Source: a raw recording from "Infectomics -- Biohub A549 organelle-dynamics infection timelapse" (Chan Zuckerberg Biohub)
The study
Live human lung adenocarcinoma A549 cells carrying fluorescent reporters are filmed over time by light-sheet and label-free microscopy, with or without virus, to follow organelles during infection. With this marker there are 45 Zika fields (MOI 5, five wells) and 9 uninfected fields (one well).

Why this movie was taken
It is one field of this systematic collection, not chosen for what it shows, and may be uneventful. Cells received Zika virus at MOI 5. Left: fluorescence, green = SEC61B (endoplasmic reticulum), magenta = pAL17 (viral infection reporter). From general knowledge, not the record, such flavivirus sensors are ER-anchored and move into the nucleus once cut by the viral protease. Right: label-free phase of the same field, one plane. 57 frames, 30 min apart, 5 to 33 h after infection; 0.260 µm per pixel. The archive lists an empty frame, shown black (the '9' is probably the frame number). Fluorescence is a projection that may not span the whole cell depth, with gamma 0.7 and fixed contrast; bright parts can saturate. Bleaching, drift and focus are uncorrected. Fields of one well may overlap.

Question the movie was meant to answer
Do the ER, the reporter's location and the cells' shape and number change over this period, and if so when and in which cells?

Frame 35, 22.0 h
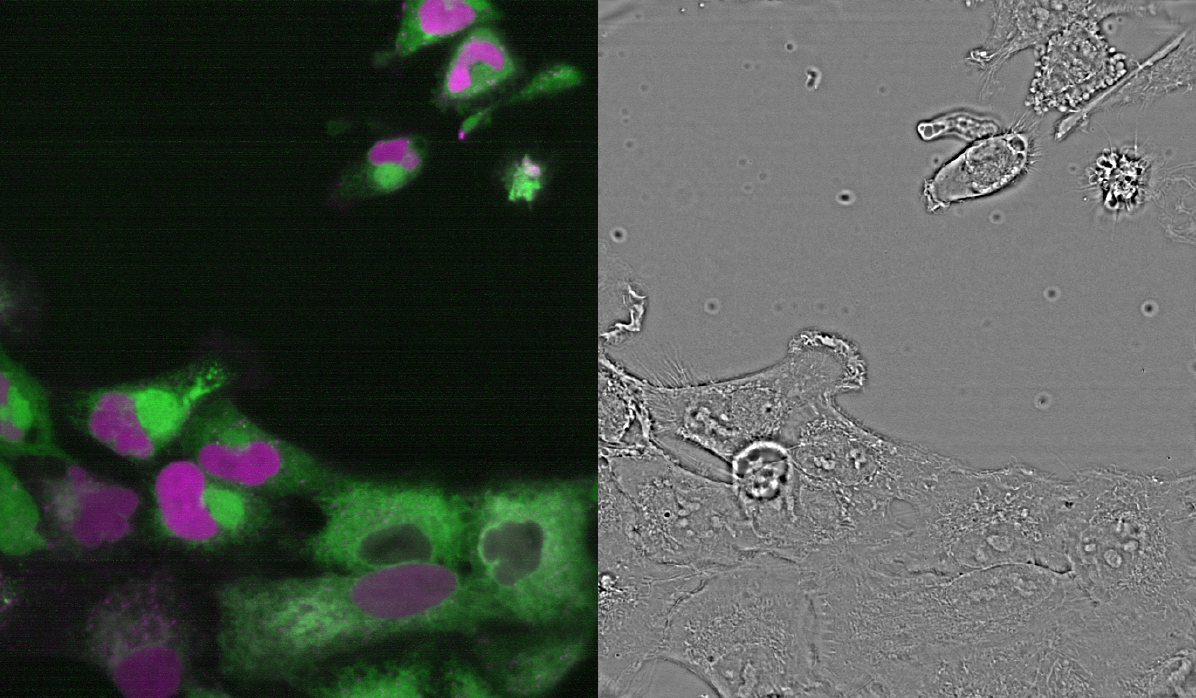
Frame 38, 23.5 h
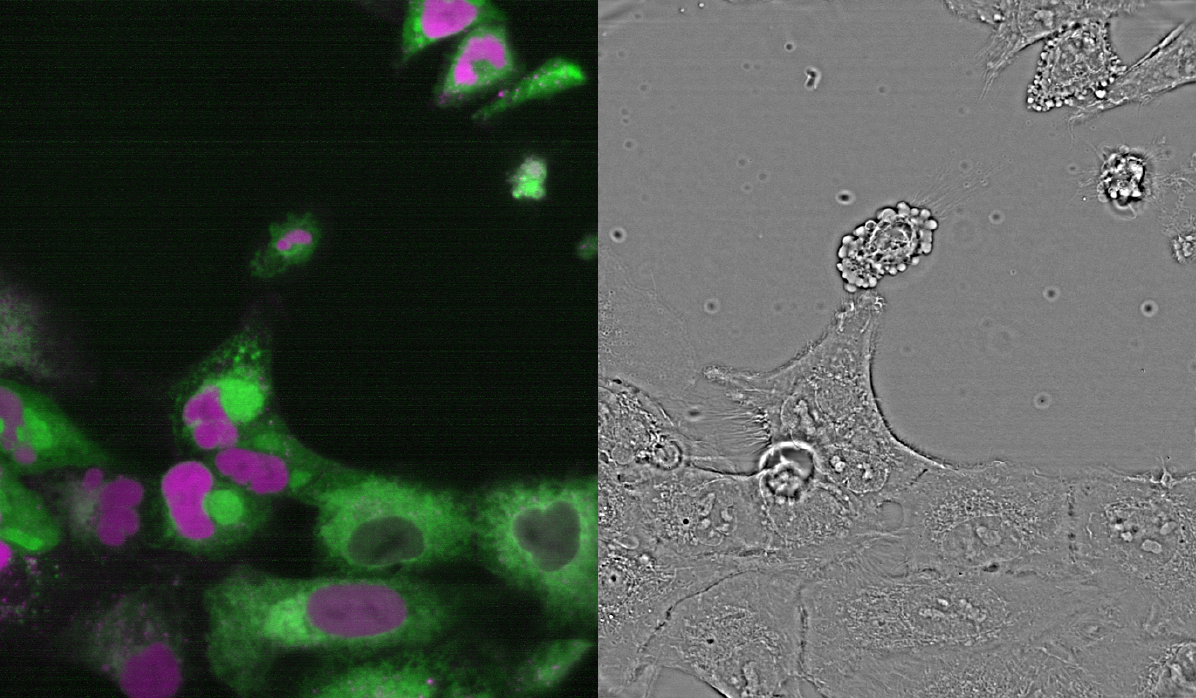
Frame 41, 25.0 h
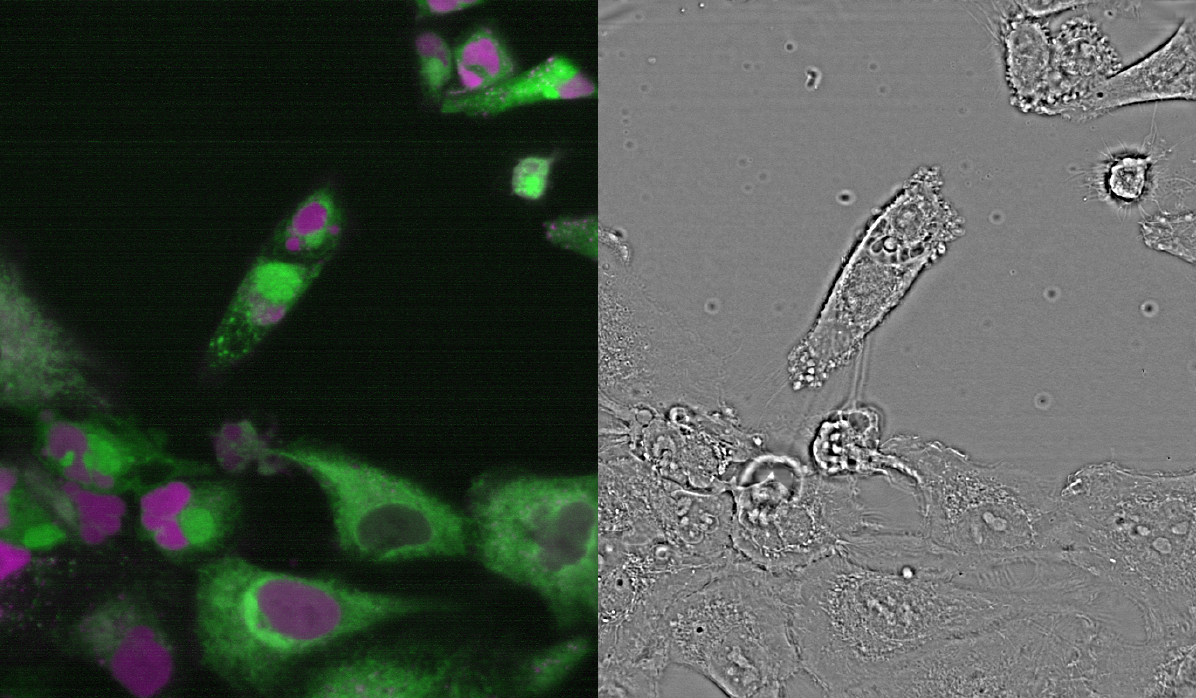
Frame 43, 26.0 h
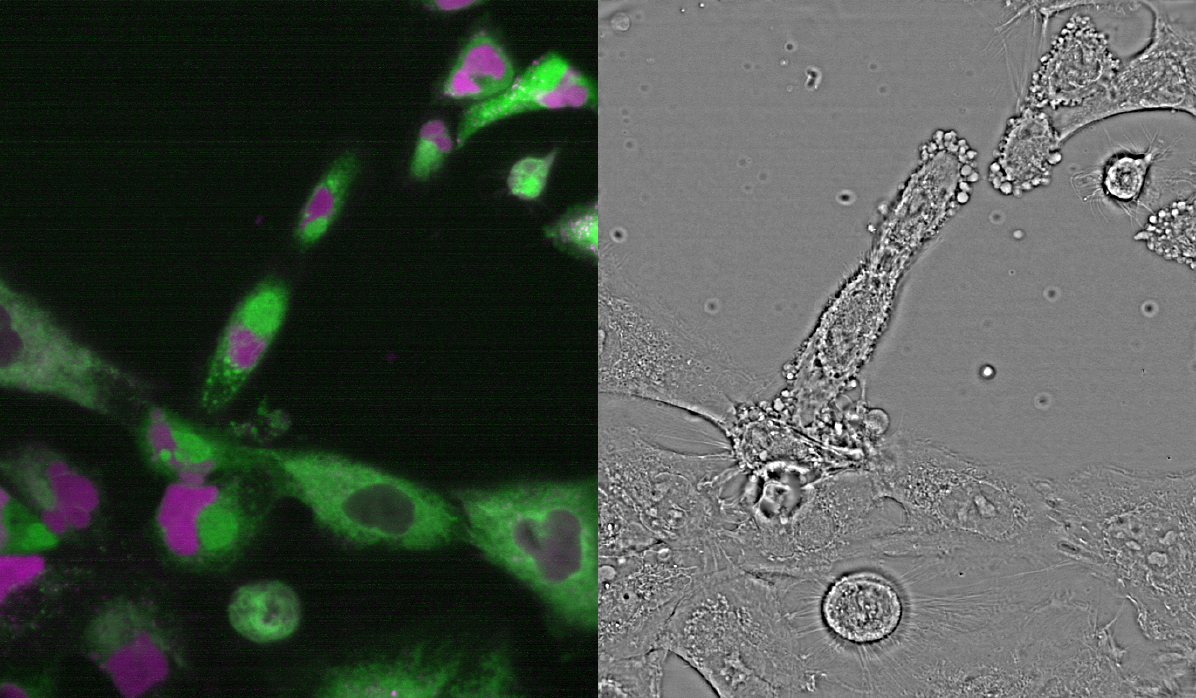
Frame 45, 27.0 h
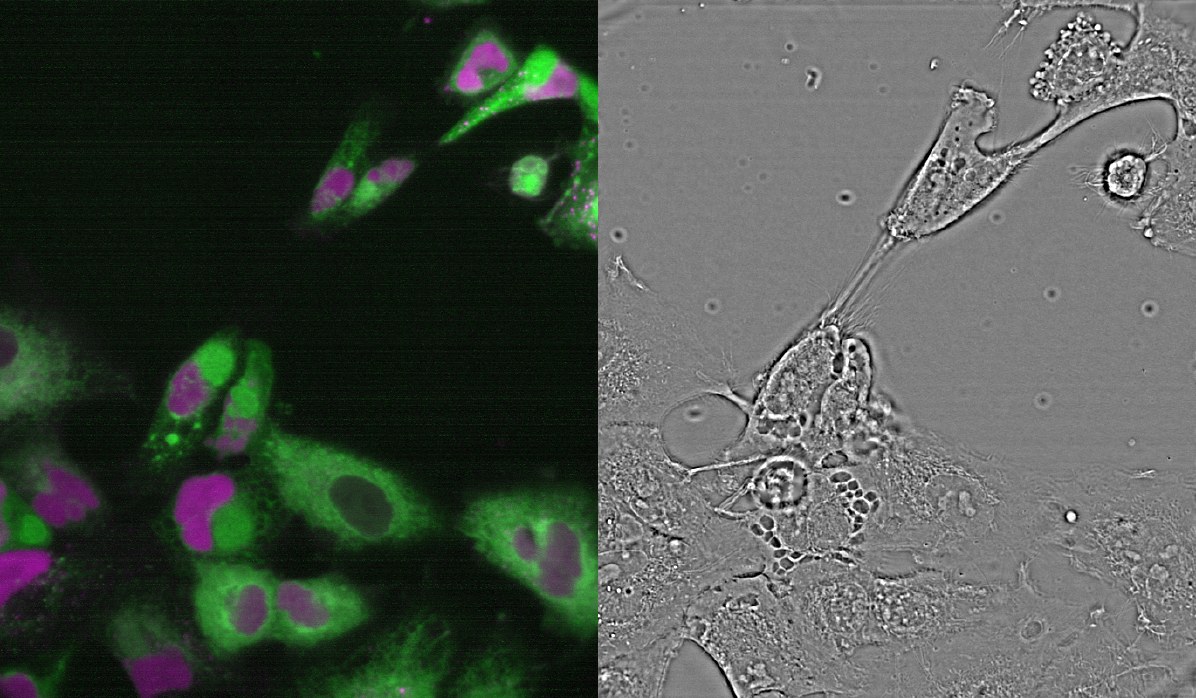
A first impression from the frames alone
Small SEC61B foci change ends of the cell when it reverses, while the large ER mass and nucleus keep their order. Seen: at 21.5-23.5 h the foci fill the advancing protrusion, and the cell's order from front to back is foci, ER mass, nucleus. At 24 h the cell lets go. By 25 h the nucleus lies between the ER mass and the foci, which now sit in the end facing the island, and the cell pulls back toward that end by 27 h. Inference: the foci pool is mobile and follows cell polarity, or is dispersed and remade at the new front, whereas the perinuclear mass is held in place. This would separate two ER populations within one cell, which fixed samples could not show. Rotation of the whole cell should have moved mass and nucleus together with the foci. SEC61B overexpression bodies remain possible.

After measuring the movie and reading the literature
ER dots swap ends when an infected cell reverses
In a Zika-infected cell that turned back, small bright ER dots ended up at the new front while the large ER lump stayed beside the nucleus; the rest of the cytoplasm changed ends at the same time, so the dots need not have been moved separately.

What is not shown comes first: single foci were not tracked at 30 min spacing, no cytoskeletal test exists, and no viral protein was stained. Whether foci are transported, swept along or remade is therefore untested.

The observation itself stands, in one cell here. A large SEC61B mass sits against the nucleus. From 21.5 to 24 h the small foci occupy the outward protrusion; from 25 h they lie at the opposite end, beyond the nucleus, and the cell travels that way. On the nucleus-mass axis their mean goes from +13 to +19 µm to -11 to -19 µm, while nucleus and mass stay about 10 µm apart and do not reverse.

The first reader's reading, mobile foci and a mass held in place, needs correction. Between 24 and 25 h the mass moved about 20 µm outward with the nucleus, and the foci about 11 µm inward. The cytoplasm changed ends with the foci: the share outward of the mass fell from 75% to 11%. The simplest account is a bulky nucleus-mass unit shifting to the new rear while cytoplasm fills the new front. Foci direction agreed with the next step in 21 of 21 steps, but so did the cytoplasm centroid in 20 of 21, so foci carry little extra information. These steps come from one cell and about four linked episodes.

Evidence against purely passive displacement: foci were nearer the tip than random cytoplasm in 5 of 14 frames, including the three after the switch; in one earlier reversal, at frames 24-25, they shifted before the cytoplasm centroid, though the left field edge cuts the cell; and the 2-3 foci in out-of-plane frame 40 were still on the old side. I therefore keep about 65% for the simple account and 20% for added transport.

A second cell, in well B4, did the same: foci east/west 15/0 to 1/7, cytoplasm east share 0.95 to 0.07, intermediate frames mixed. That is 2 cells in 2 of 4 Zika movies, found by eye. The uninfected movies offer no comparable arrangement to test.

The projection could hide foci above or below the section; it is unlikely to place them at one end for 7 consecutive frames and none at the other. Hand-drawn outlines affect the cytoplasm shares.

The record has no paper and says nothing on this. The nearest paper opened, PMC10754076, already shows small mobile and large perinuclear ER clusters in live Zika-infected cells. What is left is the change of ends during reversal, a modest extension. Imaging every minute in three dimensions with a cytoplasmic tracer would decide.

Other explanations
1. Foci carried to the new front beyond cytoplasmic displacement: about 20%. For: tip bias in 5 of 14 frames and foci leading at frame 24. Against: no bias in most frames; no single-focus tracks.
2. Foci dissolve and re-form at the new front: about 10%. For: 30 min gap, only 2-3 foci in frame 40, larger bodies in frames 39 and 44-45. Against: 4 before and 7-8 after at one threshold, but counts cannot prove persistence.
3. Whole cell turned in the plane: under 3%; direction changed 34 degrees between frames 39 and 41, not 180. A roll about the long axis would not exchange ends.
4. Cells of the pair confused: under 2%.
5. Foci at both ends, one set outside the section or projection: about 5%. The projection may miss depth and frame 40 shows focus matters; against, 0 foci at the outward end in frames 42-47 with that end visible.
6. Foci are SEC61B overexpression bodies unrelated to virus: concerns identity, not excluded. Spot density per 10,000 px is 0.1-1.1 in 2 uninfected fields, 1.1-2.4 in B2/A4/B4, but only 0.4-1.7 in this movie, overlapping; detection is impure.

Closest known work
Nearest, opened in passages: PMC10754076. Live Zika-infected cells; small peripheral ER clusters and few large perinuclear ones; small ones move to the nucleus and merge (0.0413 µm/min), not needing microtubules or actin. Same: two sizes of ER cluster in one living cell, small ones mobile. Left as new: clusters end on the other side of the nucleus when the cell reverses, without converging, in 2 cells; no reversal appears in the passages read.
PMC11915877 (opened in passages): Japanese encephalitis NS1, main and small replication organelles; no reversal in passages read.
PMC13517270 (opened in passages): Zika NS3 compartment-like structure at the nucleus with centrosome and Golgi; supports a nucleus-tethered mass.
PMC9640912 (opened in passages): live ER and protease reporter, perinuclear ER brightening in dengue infection.
PMC8699624, PMC13288479 (not opened; abstract openings): Zika viroplasm with microtubules at its core; one-sided vesicle clustering in A549.

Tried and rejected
Foci side as a special predictor of travel: rejected, cytoplasm does nearly as well, 20/21 against 21/21. Foci agree with the previous step too, 21/21, so leading is not shown in general. Side counts alone did not show which component moved; field coordinates added. Frames 26-29 (cell cut by the field edge) and 40 (out of plane) left out of summaries; frame 40's contrary foci are reported. Spot density across movies too impure for an infection test. B4 frames 29-31 are mixed (foci 11/3, 3/3, 2/2 east/west) and a neighbour touches the tail, so its outline is uncertain. Hepatitis C and confined-migration searches gave no closer case.

